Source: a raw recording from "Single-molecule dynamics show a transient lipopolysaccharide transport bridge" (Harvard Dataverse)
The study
The authors follow single dye-labelled subunits (LptA, B, C, D or E) in bacteria, inferred to be live Escherichia coli. These proteins carry LPS from the inner to the outer membrane. Some recordings change the machine, for example by arabinose induction of LptC variants or LpxC inhibition.

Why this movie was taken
It is one of several uninduced controls (no arabinose) in a dose series of LptC(G153R), a mutant with disrupted LptA binding. Yellow to white is labelled LptC, the inner-membrane-anchored subunit (tag and dye unknown), in TIRF, which lights only the cell side next to the coverslip. Blue is one inverted phase-contrast still, taken about 25 s earlier and repeated in every frame; it cannot show change and may be offset. No stimulus is recorded. There are 150 frames, 0.10 s apart (0 to 15.2 s), from a 51 s recording. The crop is a spot-rich 30.7 µm square, 0.080 µm per pixel, lightly smoothed, background-subtracted, without bleach or drift correction. Spots may bleach, blink or leave the lit zone; some may be dye on glass.

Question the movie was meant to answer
How do single LptC molecules behave over time when the mutant is not induced?

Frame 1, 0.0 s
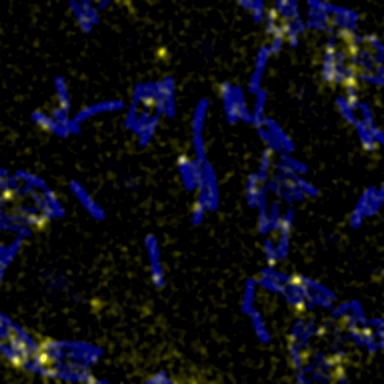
These rods, probably live E. coli, build an outer membrane whose outer leaflet is mostly lipopolysaccharide. From other work, LptB2FG in the inner membrane extracts LPS using ATP, and LptC, anchored there by one helix, passes it through its periplasmic domain to LptA and on to LptDE in the outer membrane. Because LptA bridges the two membranes, a docked LptC should be nearly immobile, whereas an unbridged LptC should wander in the inner membrane. The G153R mutation weakens the grip on LptA. Without arabinose little mutant should be made, so this control probes the machine's baseline, apart from any leaky expression.

At the start, labelled LptC appears as sparse, separate spots, consistent with few molecules being labelled and lit. The isolated rod in the close-up carries one spot near a pole, while its neighbour has none evident; that need not mean it lacks LptC, since only labelled molecules on the coverslip side show. Brighter patches in crowded microcolonies may be several molecules close together. A few spots lie away from any outlined cell and could be dye on glass, or belong to cells offset from the earlier still. One frame cannot separate bridged from diffusing LptC; persistence and movement of spots will.

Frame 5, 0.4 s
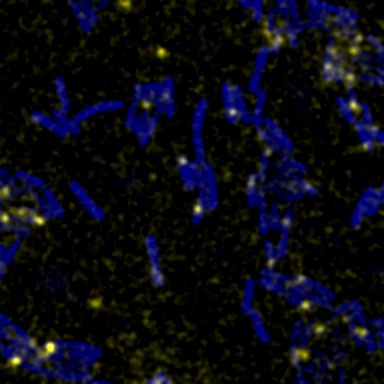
Labelled LptC already shows two behaviours. Some molecules stay put for the whole 0.4 s, as expected if LptC is held in an LptA bridge: one spot persists at the pole of a short rod in the central cluster, and another at the edge of the microcolony near the isolated long rod. Off-cell spots hold still just as well, so stillness alone does not prove docking, and 0.4 s is too short to exclude slow diffusion.

Other signals change between frames. In the isolated rod of the earlier close-up, the spot alternates between compact and smeared yet stays in the same polar third, perhaps from confined movement or weak signal. In a small cell cluster, a spot fades at one end and another appears about 2 µm away within 0.2 s. That is too far for typical inner-membrane diffusion, so these are probably different molecules, with blinking, bleaching or passage through the TIRF zone explaining the swap.

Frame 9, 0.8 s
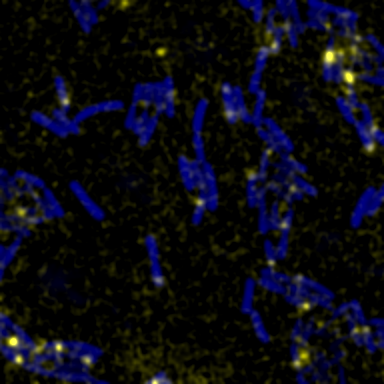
Most labelled LptC does not yet show lasting confinement. Both molecules named earlier as candidates for docking fail the test. The spot at the pole of the short central rod is gone by 0.6 s, and the one at the left microcolony's edge smears and leaves its site. LptC could have left an LptA bridge, but bleaching or blinking would look the same. A better candidate is a spot on the edge of the lower chain of packed cells, which keeps its place throughout.

In the upright rod of the three-armed cluster, newly lit LptC shifts by roughly 0.4 µm between frames yet stays inside the rod, as unbridged LptC wandering in the inner membrane might.

Bright spots also come and go in two crowded microcolonies within about 0.1 s, too fast for synthesis. The signal in the isolated rod drops out and returns near its pole. Because an off-cell spot also flickers and another vanishes, disappearance alone cannot report unbinding.

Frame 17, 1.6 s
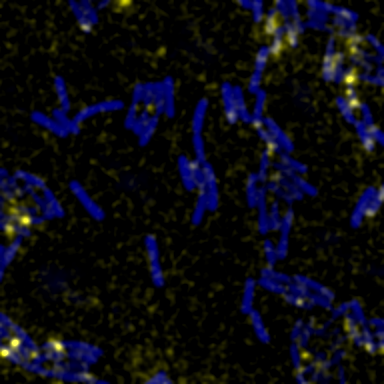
Labelled LptC now separates more clearly into a few long-held molecules and many brief ones. In the upper-right microcolony, one bright LptC spot keeps its site for the whole 0.8 s, as does another in the lower-left microcolony, within about 0.2 µm. These fit LptC anchored in LptA bridges, but several molecules in one spot, or crowding, could give the same persistence. Close to the first, an equally bright spot breaks into a diffuse patch by 1.6 s, as LptC released into the inner membrane might, or as a bright molecule bleaching over weaker ones would.

The lower-chain spot I favoured as docked is now a weaker candidate, since it dims and by 1.6 s lies about 0.5 µm away. In the isolated rod, the polar signal fades, then LptC lights up about 2.5 µm away at 1.3 to 1.5 s and disappears. Diffusion cannot plausibly cover that distance in 0.1 s, so this is probably a second molecule, and the rod's signal should not be read as one confined LptC.

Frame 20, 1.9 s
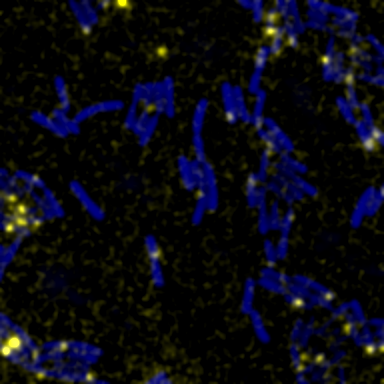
Labelled LptC still divides into held and mobile or transient signals, but one candidate for bridging weakens. In the lower-left microcolony, two bright neighbouring spots keep their sites throughout, consistent with LptC held by LptA, or with several labels or stuck dye. Along the adjoining cell, LptC signal spreads out at 1.7 s, is lost at 1.8 s and returns faintly by 1.9 s, as a mobile molecule or different molecules could. The upper-right spot I favoured as anchored dims in place; bleaching, blinking or release could each explain that.

In the left microcolony, LptC resolves into several separate spots by 1.8 s, supporting the view that its bright patches contain multiple molecules. In the isolated upright rod, LptC relights at 1.7 s within about 0.3 µm of the site it occupied at 1.3 to 1.5 s, as a blinking, loosely held molecule might. It nearly fades, then returns at the same level along the rod but about 0.4 µm across its width. One LptC moving in the membrane could do this, although an off-cell spot also brightens abruptly.

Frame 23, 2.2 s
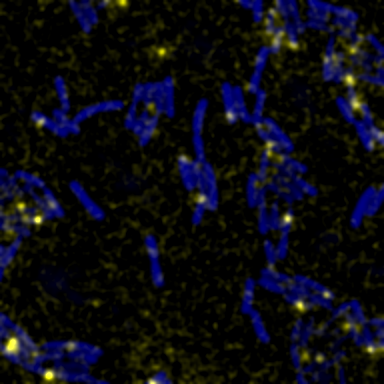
Labelled LptC wanders and may also pause, and one of my bridging candidates loses support. I read the two bright neighbours in the lower-left microcolony as held, but the gap between them shrinks from about 1 µm at 2.0 s to a partial merger by 2.2 s, while the brighter one stays put. The dimmer LptC probably diffused in the inner membrane, although bleaching plus a newly lit molecule could mimic this. Along that microcolony's lower edge, another signal shifts about 0.5 µm, then brightens and holds from 2.1 s, as if a wandering LptC were captured by an LptA bridge; two steady frames cannot establish docking.

A steadier candidate sits at the lower pole of a short paired rod, unmoved throughout. The left microcolony drops from about five spots to two, one brightening in place. The isolated upright rod's LptC brightens at one site, then nearly vanishes at 2.1 s. An off-cell spot dims and recovers without moving, so such losses need not mean unbinding.

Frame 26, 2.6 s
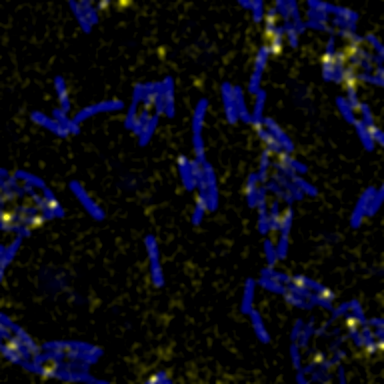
Labelled LptC keeps turning over between sites, and only a few molecules behave as bridged ones should. The signal at the right-hand end of the lower packed chain holds its place for the whole 0.4 s, and one at the left microcolony's outer edge stays within about 0.1 µm while brightening. That LptC may have slowed as LptA caught it, but deeper entry into the TIRF zone or a second label would also brighten it.

Two readings from 2.2 s need correcting: LptC at the short paired rod's pole is gone by 2.3 s, and the apparent capture along the lower-left edge fades just as quickly, so neither shows lasting docking.

The bright merged signal in that microcolony dims near its site over successive frames, favouring bleaching of several molecules over release, although one could have diffused away. Beside the central chain, another LptC signal dims and spreads by 2.6 s, which fits release into the inner membrane. An off-cell spot dims in place too, so only the spreading hints at unbinding.

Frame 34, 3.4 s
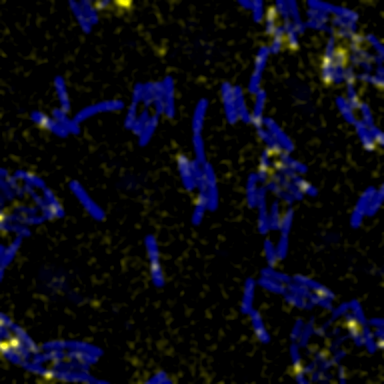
Labelled LptC still includes a few molecules held long enough to suggest LptA bridging, while others spread within their cells. At the right-hand end of the lower packed chain, LptC keeps its site until 3.3 s, strengthening that docking candidate, then dims and sits about 0.4 µm away. Another signal, in the lower-right microcolony, varies in brightness but stays within roughly 0.2 µm for most of the interval. The left microcolony's outer-edge LptC shifts about 0.4 µm and flickers but stays lit, so it is held loosely at best.

In the isolated upright rod, a faint signal moves about 1 µm toward the lower pole between 2.9 and 3.4 s, the pace expected of unbridged LptC diffusing in the inner membrane.

In the central chain, compact LptC at 2.9 s broadens and breaks into several spots by 3.4 s. Release into the inner membrane could cause this, but so could several molecules lighting separately. The upper-right microcolony's bright edge signal similarly smears at 3.3 s, then resolves into two spots, so it probably held more than one molecule.

The reverse occurs beside the central patch: diffuse LptC becomes compact by 3.1 s near a rod's end, possibly slowed by capture, though it still drifts.

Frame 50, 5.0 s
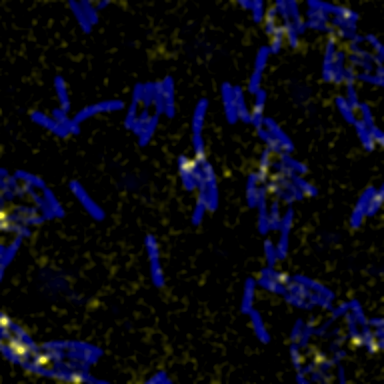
A few LptC molecules now stay put for well over a second, the behaviour expected if LptA bridges them to the outer membrane. At the left microcolony's outer tip, LptC holds within about 0.2 µm from 3.3 to 4.8 s. It has been lit within about 0.4 µm of that site since 2.2 s, then is lost by 4.9 s, through bleaching, blinking or release. In the short rods at the field's edge, below the upper-right microcolony, another LptC stays within about 0.3 µm from 3.9 s onward. The paired rods above the central chain look different: LptC bright near one pole at 3.7 s spreads, lies about 0.7 µm along the cell at 4.1 to 4.3 s, and is back near the pole by 4.6 s, as mobile LptC or exchanging molecules would be.

In the lower-right microcolony, two LptC sites about 1 µm apart are lit together from 3.8 s, and they flicker independently, so they are neighbouring molecules rather than one undocking. The lower chain's right-end candidate is lost by 3.7 s.

Signal at the central short rod's pole intensifies and spreads toward its neighbour, so several molecules probably contribute. In the isolated upright rod both ends are lit at 4.0 s, so two molecules are present; the upper one slides about 0.7 µm toward its pole by 4.3 s, as unbridged LptC would. A persistent off-cell spot still limits any docking claim.

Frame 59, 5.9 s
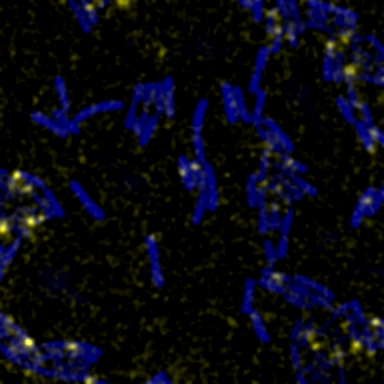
LptC in the isolated upright rod now supports the earlier reading of two separate molecules: from 5.4 to 5.7 s both poles are lit together. The upper LptC, lit from 5.1 s, stays in the polar region but drifts roughly 0.5 µm toward the cell tip, dimming by 5.9 s. The lower one is lit for about 0.5 s and creeps about 0.3 µm poleward. Drift at both ends fits slow movement in the curved polar membrane better than a rigid LptA bridge, although weak signal adds jitter.

In the left microcolony, the bright outer signal weakens by 5.3 s, then LptC lights at several separate sites. One new spot stays within about 0.2 µm from 5.6 to 5.9 s, a brief docking candidate, while another spreads and fades by 5.9 s, as mobile LptC would. These molecules were probably unblinking or entering the lit zone; synthesis would be too slow.

Along the lower-left microcolony, bright LptC largely dims by 5.5 s before fewer spots return. The nearby off-cell spot, fixed until 5.7 s, also disappears, so loss without spreading remains poor evidence for release.

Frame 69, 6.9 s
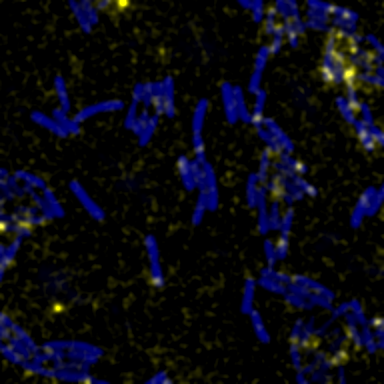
Labelled LptC shows both expected behaviours here. At the right edge of the central chain, one signal shifts about 0.8 µm by 6.4 s, then keeps its site through 6.9 s, as LptC slowed by an LptA bridge might. In the short rods at the field's edge, LptC sits within about 0.1 µm from 6.0 to 6.6 s, another brief hold in a less crowded place. In the upper-right microcolony, another holds within about 0.3 µm from 6.2 s while weaker LptC lights around it, so several molecules may contribute. By contrast, LptC in the paired rods above the central chain moves roughly 0.7 µm along the cell between 6.1 and 6.6 s, then dims, which fits unbridged diffusion.

In the isolated upright rod, upper-pole LptC brightens at 6.1 s, so its dimming at 5.9 s was only flicker; it is gone by 6.3 s, and the opposite pole is lit from about 6.5 s, probably another molecule. A bright spot appears far from any cell at 6.8 s, probably dye landing or unblinking on glass, so sudden appearance cannot report LptC recruitment.

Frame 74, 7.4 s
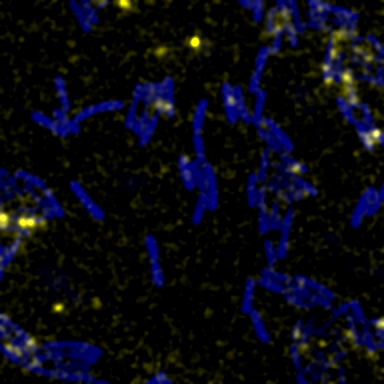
Labelled LptC at the right edge of the central chain stays the best docking candidate. It keeps its site within about 0.1 µm until 7.2 s, so it has been held for roughly 0.8 s, then shifts about 0.35 µm inward while still bright. An LptA bridge that lets go briefly could explain this, but so could a neighbouring molecule lighting up. Its partner at the adjacent tip holds until 7.2 s and has faded by 7.4 s.

In the left microcolony, LptC brightens and holds until 7.2 s, stretches, and resolves by 7.4 s into two spots about 0.7 µm apart, so at least two molecules contribute.

In the paired rods above the central chain, LptC lights near the lower end at 7.1 s, and a spot about 1.5 µm away replaces it by 7.3 s. That is too far for membrane diffusion in 0.1 s, so these are probably different molecules. The isolated upright rod's polar LptC lasts only until 7.0 s.

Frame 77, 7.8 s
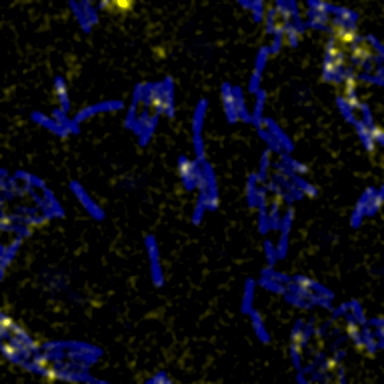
Labelled LptC loses its brightest sites in the left microcolony, and part of that loss looks like movement rather than plain bleaching. The two neighbouring spots resolved at 7.4 s blur into a broad patch at 7.5 s, leave one compact spot at 7.7 s, and are nearly gone by 7.8 s. LptC let go into the inner membrane would spread like this, but one molecule bleaching while another moves fits equally well. Two bright off-cell spots dim sharply at 7.5 s without spreading, so dimming alone still says nothing about unbinding.

The docking candidate at the right edge of the central chain weakens: LptC dims from 7.5 s and lies about 0.5 µm back outward by 7.8 s, as if held only loosely, or replaced by a neighbour.

Meanwhile LptC lights at 7.7 s in the three-armed cluster's upright rod and along the lower edge of the lower-left microcolony. Both signals stay within about 0.2 µm to 7.8 s, too briefly to distinguish an LptA bridge from slow diffusion.

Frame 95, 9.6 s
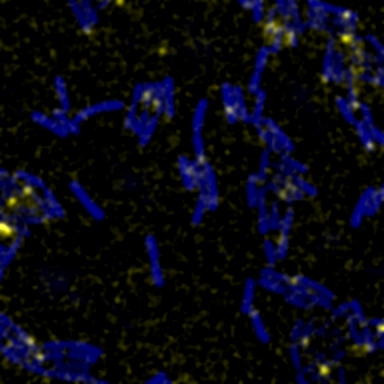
A long-held LptC now stands out at the upper edge of the lower-left microcolony, near its junction with the next group of cells. From 7.9 to 9.6 s it is lit in every frame and stays within about 0.4 µm, dimming only near the end, while its bright neighbours largely disappear. An LptA bridge would hold LptC this way, although very slow diffusion or several molecules there would also fit.

In the isolated upright rod, LptC lights about a third of the way along from 8.3 to 8.9 s and stays within about 0.4 µm. This is close to where LptC sat at 1.3 to 2.0 s, so the site may be favoured for docking, or one molecule there may blink.

LptC in the three-armed cluster's upright rod instead creeps about 0.5 µm along the cell by 8.4 s, then fades, so it was probably unbridged or only loosely held. At the left microcolony's lower edge, LptC flickers near its site until 8.7 s, lies about 0.7 µm away by 9.0 s, and is gone by 9.3 s, as release into the inner membrane or a second molecule might produce.

In the upper-right microcolony, the bright signal is lost by 8.7 s and back at its site by 9.6 s: a docked molecule blinking, or a newcomer, but not proof of continuous binding. The docking candidate at the central chain's edge is gone.

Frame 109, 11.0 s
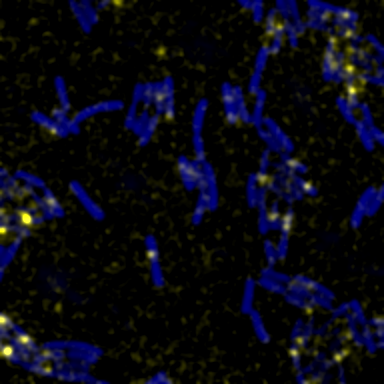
The isolated upright rod now gives the cleanest case of held LptC so far. Dark since 9.0 s, LptC relights there at 9.9 s about 0.2 µm from its earlier site and stays within roughly 0.25 µm in every frame through 11.0 s. A simple single-helix protein diffuses in this membrane at about 0.4 µm²/s [PMC4276291], so unbridged LptC would typically have travelled over 1 µm. The spot sits about a third of the way along the cell, so polar curvature cannot explain the confinement, and no neighbouring cells crowd it. An LptA bridge fits well. However, the inner-membrane protein TonB stays within zones about 0.27 µm in radius [PMC5147803], so confinement alone does not prove a tether, and an off-cell spot that persists as long shows that stuck dye could mimic it.

LptC at the lower-left microcolony's upper edge stays lit near its site until about 10.6 s, then lies about 0.4 µm away from 10.8 s, which suggests loose holding or exchange of molecules. The returned upper-right LptC stays near its site until 10.3 s, then is lost by 10.5 s. In the left microcolony, LptC near one site dims at 10.5 s and recovers brighter by 10.8 s, perhaps by blinking or from additional molecules.

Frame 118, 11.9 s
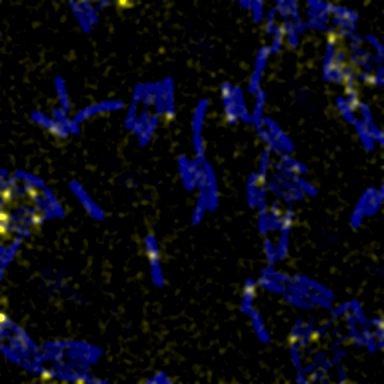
LptC in the isolated upright rod strengthens as a case of a held molecule. It stays within about 0.3 µm, so the site has now been occupied for roughly 2 s, longer than an unbridged inner-membrane protein would normally linger. Its brief dimming and smearing toward the upper pole around 11.4 to 11.6 s, then return, suggests jitter in a tethered complex or weak signal rather than release. An LptA bridge to the outer membrane remains the likeliest tether.

The left microcolony shows faster turnover: one bright signal resolves into several at 11.2 s, most dim by 11.4 s, and LptC lights at other sites by 11.8 s. Several molecules bleaching, moving and unblinking fit better than one undocking. In the lower-left microcolony, an upper-edge LptC holds its site until 11.4 s, then is lost without evident spreading, so release is unproven.

In the paired rods above the central chain, LptC sites about 2 µm apart are lit together, supporting the 7.4 s reading of separate molecules. The lower one is in place by 11.1 s and stays within about 0.1 µm to 11.9 s, tighter than the isolated rod's spot; the upper one drifts about 0.5 µm.

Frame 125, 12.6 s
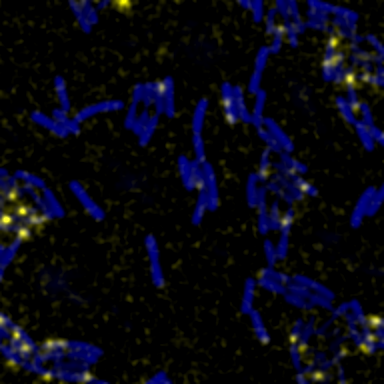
LptC in the isolated upright rod disappears and then returns to its site, which changes how I read it. The spot holds until 12.0 s, is dark or nearly so at 12.1 and 12.2 s, and relights at 12.3 and 12.4 s within about 0.25 µm. That fits blinking by a molecule still tethered, probably through LptA, though a newcomer could occupy the same place. A second LptC lights at the lower pole from 12.2 s and is lit together with the first at 12.3 and 12.4 s, so the early loss was not one molecule diffusing poleward. Both are nearly gone by 12.6 s.

The central chain gives a steadier candidate: LptC at its lower right edge stays within about 0.2 µm for the whole 0.7 s while varying in brightness.

Along the lower-left microcolony's adjoining cell, a spot lit by 12.2 s becomes two about 1 µm apart at 12.5 s, then an elongated band. Several molecules lighting or moving explain this better than one release.

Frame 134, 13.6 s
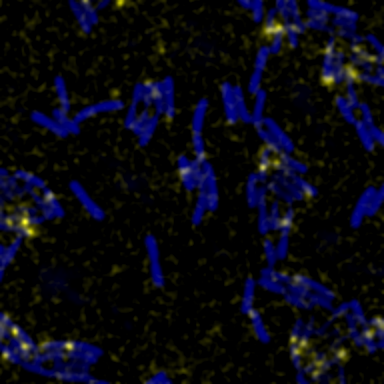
Two neighbouring LptC sites on the upper edge of the lower-left microcolony stay lit for the full second, about 1.2 µm apart and each within roughly 0.3 µm. Free inner-membrane proteins would be expected to wander farther, so LptA bridges probably hold both. LptC at the central chain's lower right edge also keeps its site, now for about 1.7 s in all, making it one of the strongest docking candidates. In the less crowded paired rods above that chain, LptC near the lower pole stays within about 0.1 µm in every frame until 13.1 s, about 2 s in all, then drifts roughly 0.4 µm along the cell and fades, as a docked molecule let go might. Replacement at the same site remains possible for each.

Other molecules are less settled. In the left microcolony, about five sites drop to two by 13.0 s; the lower-edge LptC shifts about 0.5 µm, then holds within 0.1 µm to 13.6 s, as if captured. The bright upper-right LptC holds until 13.5 s, then dims into a patch, through release or bleaching.

The isolated upright rod's tethered site stays dark here, through bleaching, loss or a long blink.

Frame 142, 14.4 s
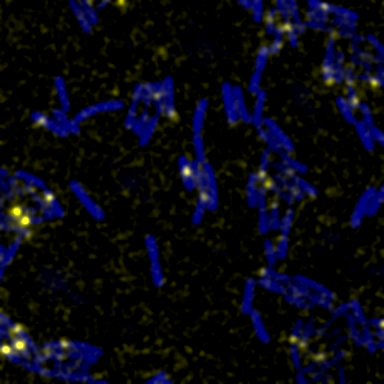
Several LptC molecules now stay at fixed sites in the left microcolony, as bridged ones should. LptC near its right-hand outer edge stays within about 0.1 µm for the whole 0.8 s, the tightest hold there. The bright inner signal stays within roughly 0.3 µm, while its upper neighbour flickers about 1 µm away. Their merging and separating probably reflects several molecules lighting close together, not unbinding. The lower-edge LptC I read as captured shifts about 0.3 µm after 13.9 s and fades, so any hold was short.

At the central chain's lower right edge, the strong candidate reaches about 2.2 s, then is lost by 14.2 s without clear spreading; bleaching is as likely as release.

The upper of the two edge sites in the lower-left microcolony keeps its place to 14.0 s, is nearly dark at 14.1 to 14.2 s, and is lit again within about 0.2 µm by 14.3 s, as a tethered molecule blinking would be. Its neighbour dims and creeps about 0.3 to 0.4 µm, so that hold is looser. On the adjoining cell, LptC dims at 13.7 s and another spot lights about 1.6 µm away at 13.8 s; both sites are lit together by 14.0 s, so these are separate molecules. An off-cell spot blinks in place too, so stillness alone cannot establish bridging.

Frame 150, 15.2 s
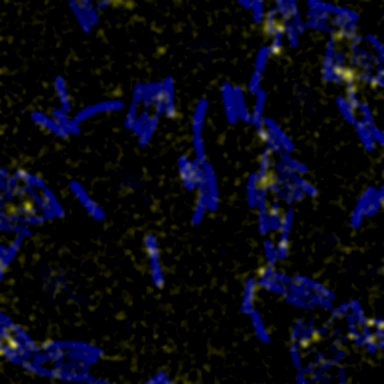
Labelled LptC loses several of its brightest sites, with movement clearer than simple fading in only one. At the central short rod's pole, LptC stays near its site until 14.9 s, then broadens over three frames into a patch about 1 µm wide. That could be release into the inner membrane, though the site probably holds several molecules.

In the left microcolony, the bright inner LptC holds within about 0.15 µm, dims sharply by 14.9 s, and is replaced by weaker spots almost 1 µm away. Bleaching plus other molecules fits best. The outer-edge LptC I called the tightest hold shifts about 0.3 µm while flickering, then is lost by 15.1 s.

LptC at the left end of the lower packed chain settles within about 0.2 µm from 14.4 s to the end, and an LptA bridge could hold it. A spot on the lower-right microcolony's edge is steadier still, within about 0.1 µm until 14.8 s, but as motionless as dye on glass.

In the isolated upright rod, LptC lights once more about a third of the way along, at 14.6 and 15.1 to 15.2 s, and near the lower pole by 15.1 s. Repeated use of both places fits favoured docking sites or blinking molecules. The baseline thus looks like a mix of held and mobile LptC, with bleaching and blinking limiting any estimate of how long bridges last.

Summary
In E. coli, LptC sits in the inner membrane and passes LPS from LptB2FG to LptA, which bridges to LptDE in the outer membrane. LptC should therefore be nearly still when bridged and wander when unbridged. Labelled LptC here behaved as a mixture. Many molecules lit for only a few tenths of a second, and some shifted within their cells, as in the paired rods from 6.1 to 6.6 s and the isolated upright rod from 4.1 to 4.3 s. A minority stayed at one site for about 2 s or more: at the left microcolony's outer tip from 2.2 to 4.8 s, at the lower-left microcolony's upper edge from 7.9 to 10.6 s, in the isolated upright rod from 9.9 to 12.0 s, near a pole of the paired rods from 11.0 to 13.1 s, and at the central chain's lower right edge for about 2.2 s before 14.2 s. LptA bridges probably held at least some of these. A few sites ended in spreading or drift, as at the central short rod's pole by 15.2 s, which suggests release. Most simply vanished, so bleaching, blinking and unbinding stay mixed. Crowded microcolonies often held several molecules per bright patch.

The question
The movie answers partly. Single LptC molecules without induction look heterogeneous: brief or mobile signals alongside holds of about 1 to nearly 3 s. In-cell sites followed for at least 2 s numbered 31, against about 4 when the frame order was shuffled, so chance overlap does not explain them; three other uninduced recordings gave 30 to 36, against 1 to 11. The best evidence for holding is the isolated rod at 9.9 to 12.0 s, because no neighbours confuse it and a free single-helix protein at about 0.4 µm²/s [PMC4276291] would have spread well over 1 µm. An off-cell spot stays within about 0.2 µm at 0.0, 2.2, 6.9, 11.0 and 15.2 s, so stage drift does not explain larger shifts. Bridging is still inferred: stuck dye also holds still, and TonB is confined within zones about 0.27 µm in radius [PMC5147803]. In its favour, the inner-membrane protein TolA loses mobility when coupled to outer-membrane proteins [PMC5852019]. Bound fractions and true lifetimes cannot be read here. Two induced recordings fell on either side of the uninduced range in the same count scaled to the number of spots, so no mutant effect can be claimed.

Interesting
1. In the isolated rod, LptC lights about a third of the way along at 1.3 to 2.0, 8.3 to 8.9, 9.9 to 12.4, 14.6 and 15.2 s, all within about 0.5 µm, and near the lower pole at 0.0, 5.4 to 5.8, 6.5 to 7.0, 12.2 to 12.5 and 15.2 s. Bridges might form repeatedly at preferred sites, or one molecule might blink. Confidence in the recurrence is good, in its cause low. Localisation maps over many isolated cells, compared with randomised positions, would test it.

2. The slanted rod beside the left microcolony shows no LptC spot in any of the 150 frames, no more signal than empty glass, while crowded cells light often. Cells may differ in LptC amount, or only in labelling or contact with the coverslip. The contrast is clear, its cause unknown. A membrane dye and total LptC fluorescence in each cell would separate these.

3. Some LptC moves and then holds, as at the central chain's right edge from 6.4 to 7.2 s, before shifting again, and the paired rods' held LptC drifts about 0.4 µm after 13.1 s before fading. Bridges may be captured and lost within one to a few seconds. Confidence is low, since molecules can swap. Sparser labelling with a more stable dye, tracked with and without LptA depletion, would test this.

